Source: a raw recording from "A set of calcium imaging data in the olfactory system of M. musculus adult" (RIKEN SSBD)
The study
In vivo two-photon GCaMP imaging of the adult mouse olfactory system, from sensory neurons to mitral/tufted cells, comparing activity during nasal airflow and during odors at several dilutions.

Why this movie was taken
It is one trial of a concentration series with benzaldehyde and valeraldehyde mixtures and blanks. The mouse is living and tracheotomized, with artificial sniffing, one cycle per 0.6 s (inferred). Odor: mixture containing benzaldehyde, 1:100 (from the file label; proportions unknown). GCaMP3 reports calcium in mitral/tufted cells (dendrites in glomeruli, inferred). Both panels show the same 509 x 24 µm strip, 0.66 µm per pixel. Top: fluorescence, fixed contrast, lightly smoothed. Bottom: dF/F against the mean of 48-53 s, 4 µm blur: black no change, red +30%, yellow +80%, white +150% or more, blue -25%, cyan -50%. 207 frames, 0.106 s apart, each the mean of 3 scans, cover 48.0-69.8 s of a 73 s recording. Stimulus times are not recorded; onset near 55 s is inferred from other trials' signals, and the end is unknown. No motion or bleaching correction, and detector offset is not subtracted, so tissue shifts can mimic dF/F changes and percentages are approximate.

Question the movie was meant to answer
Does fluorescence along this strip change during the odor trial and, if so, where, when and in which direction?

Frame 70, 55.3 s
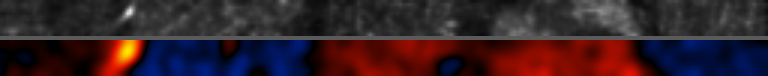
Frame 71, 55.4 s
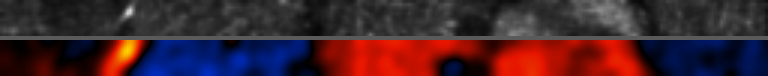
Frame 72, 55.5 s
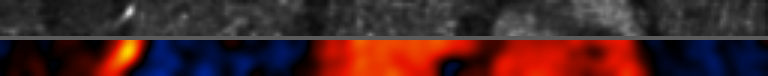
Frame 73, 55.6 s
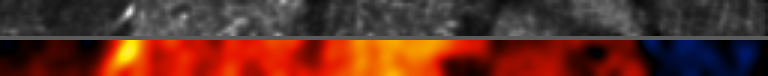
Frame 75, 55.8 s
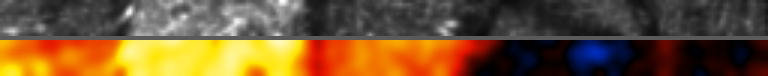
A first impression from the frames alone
Brief excitation turns into lasting suppression, with no second excitation as the odor response ends. Seen: the patch rises to about +25% at 55.4-55.5 s, is back at baseline by 55.8 s and falls to about -25% by 56.3 s. It then stays about a third below baseline to 69.8 s, although neighbors collapse from 61.3 s. Context from the notes: benzaldehyde mixture at 1:8100 excites this patch to about +140%. Inference: if nasal concentration rises and falls gradually, it should pass the exciting range twice, yet only the onset shows excitation. The state would then depend on history as well as current concentration. Candidates are failure or adaptation of strongly driven sensory neurons, lasting presynaptic inhibition, or odor lingering at a suppressive level. Neighbor-driven inhibition alone fits poorly, because the suppression outlasts most neighboring excitation.

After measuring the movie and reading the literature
Strong odor briefly excites, then silences one glomerulus
In one mouse, a glomerulus-sized patch of the olfactory bulb went dark and stopped following the sniffs in both of the two strongest-odor trials opened, after a clear half-second brightening in one of them, and stayed dark to the end of the recording, about 8 seconds after responses elsewhere fell; the cause was not tested, and odor lingering in the nose is a simple possibility.

The deciding tests are missing: nobody recorded odor in the nose, sensory input or recovery beyond 69.8 s. What follows separates what is seen from what is guessed.

Seen. One glomerulus-sized patch in one mouse (mitral/tufted identity inferred) rises to +24% at 55.4-55.5 s, twice its largest pre-odor sniff peak, passes baseline near 55.8 s and settles at about -35% until the movie ends. After neighbors fall, from 61.3 s, it never exceeds -34.1%. Its sniff rhythm, about 10% before odor, drops to 0.1%, and the gray panel shows the same. The patch becomes as dark as the gap between glomeruli.

Across movies, lasting silence occurs in 2 of 2 trials at 1:100 and 0 of 3 others. Clear excitation before lasting silence occurs in 1 of 5; in the valeraldehyde trial at 1:100 the onset peak only equals the baseline maximum. At 1:2700 of that mixture, suppression is mild and reverses; at 1:8100 of benzaldehyde the patch is only excited; the blank shows neither.

Could processing have made it? Each frame averages three scans and the map is blurred by 4 um. Neither removes a 0.6 s rhythm from one patch while neighbors keep theirs. Clipping is negligible and the late patch keeps its texture (correlation 0.94). Detector offset makes percentages approximate. The excerpt hides recovery after 69.8 s.

The step to history dependence is not established, because it needs odor to fall back through the exciting range during the recording. At 1:8100 this patch remains at +102% some 5-8 s after offset; from a nominally 81-fold higher dose, decline at that pace (tau 13 s) would take about a minute. Lingering odor with lost sensory drive is therefore the simplest account.

Several results oppose it. At Val 1:2700 the patch recovers within about a second, with no second excitation; none appears in 0 of 3 suppressed trials. In this movie the middle area returns to baseline quickly. The 13 s decay may be neural. The patch's rhythm is already weak before odor in 2 of 5 trials. Inhibition from neighbors is not excluded either, because they stay elevated and the patch is at its floor.

The nearest paper opened, PMC8059884, reports biphasic responses and weaker sniff coupling at high concentration. New relative to the passages read is complete, lasting loss of airflow rhythm in a glomerulus that low dose excites. The source paper was unavailable. Measuring odor at the nose and following recovery for two minutes would decide.

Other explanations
1. Odor-driven lateral or presynaptic inhibition (about 22%). For: neighbors remain at +21 to +29% to the end in both 1:100 trials, and suppression is weaker where neighbors are less driven (Val 1:2700, +37%). Against: neighbor drive falls about fourfold while the patch stays flat. This objection is weak, because the patch is at the fluorescence floor. Published dual imaging finds suppression nearly always with reduced glutamate, which still allows presynaptic inhibition.

2. History dependence after odor has cleared (about 15%). For: no second excitation in 0 of 3 suppressed trials; lasting post-odor suppression with reduced rhythm in two other area-trials (left glomerulus, Val 1:2700, -14%, amplitude 4.8 to 1.0; small structure, Bz 1:8100, -12 to -18%, 3.6 to 0.8). Against: no evidence that concentration passed the exciting range within 8 s. The deciding test (ramp down with measured odor) cannot be run here.

3. Receptor-level inhibition by a mixture component (about 7%). Composition unknown; untestable.

4. Tissue shift, focus, clipping or bleaching (about 1%). Against: texture correlation 0.94 and 0.93, almost no clipped pixels, repetition in a second trial. Val 1:100 did show vertical sub-strip shifts up to 1.8 px (1.2 um) near 62.5 s, after its suppression was established.

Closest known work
NEAREST OPENED: PMC8059884 (passages read), glutamate onto mitral/tufted cells in mice. Same: biphasic responses in 3.5% of glomerulus-odor pairs (26/748); more adaptation and less sniff coupling at the highest concentration; calcium suppression nearly always with glutamate suppression. Left as new relative to the passages read: the same glomerulus changing from excitation at low dose to complete loss of airflow rhythm at high dose, lasting 8 s past offset, in 2 of 2 trials.

PMC11908152 (passages read): mitral/tufted glomeruli whose response rises then falls with concentration, more so in sensitive ones; benzaldehyde among the odors; model uses interglomerular inhibition. Differs: such glomeruli were still excited at high dose and the drop was not rapid adaptation.

PMC7198493 (passages read): sustained depolarization silences receptor neurons, including under mechanical stimulation; shown in OMP-knockout cells, while normal cells kept firing, which counts against simple transfer to a normal mouse.

PMC6397952 (passages read): mitral/tufted responses depend on concentration in the previous sniff; different stimulus and timescale.

PMC4585128 (passages read): 30 s of odor reduces later responses for minutes, attributed to sensory adaptation; test responses, not a silenced baseline.

PMC6666444 (Lecoq 2009): not available to open.

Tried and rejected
A first colour decode with a wrong path inflated small values; replaced by the measured path and cross-checked on the gray panel. Cycle-fit residuals after about 55.9 s were not used, because the rhythm being subtracted has stopped. Full-strip shift estimates for Bz 1:8100 failed at two times (false 341 px matches). The argument that neighbor inhibition fits poorly was weakened twice: neighbors stay elevated and the patch is at a fluorescence floor.

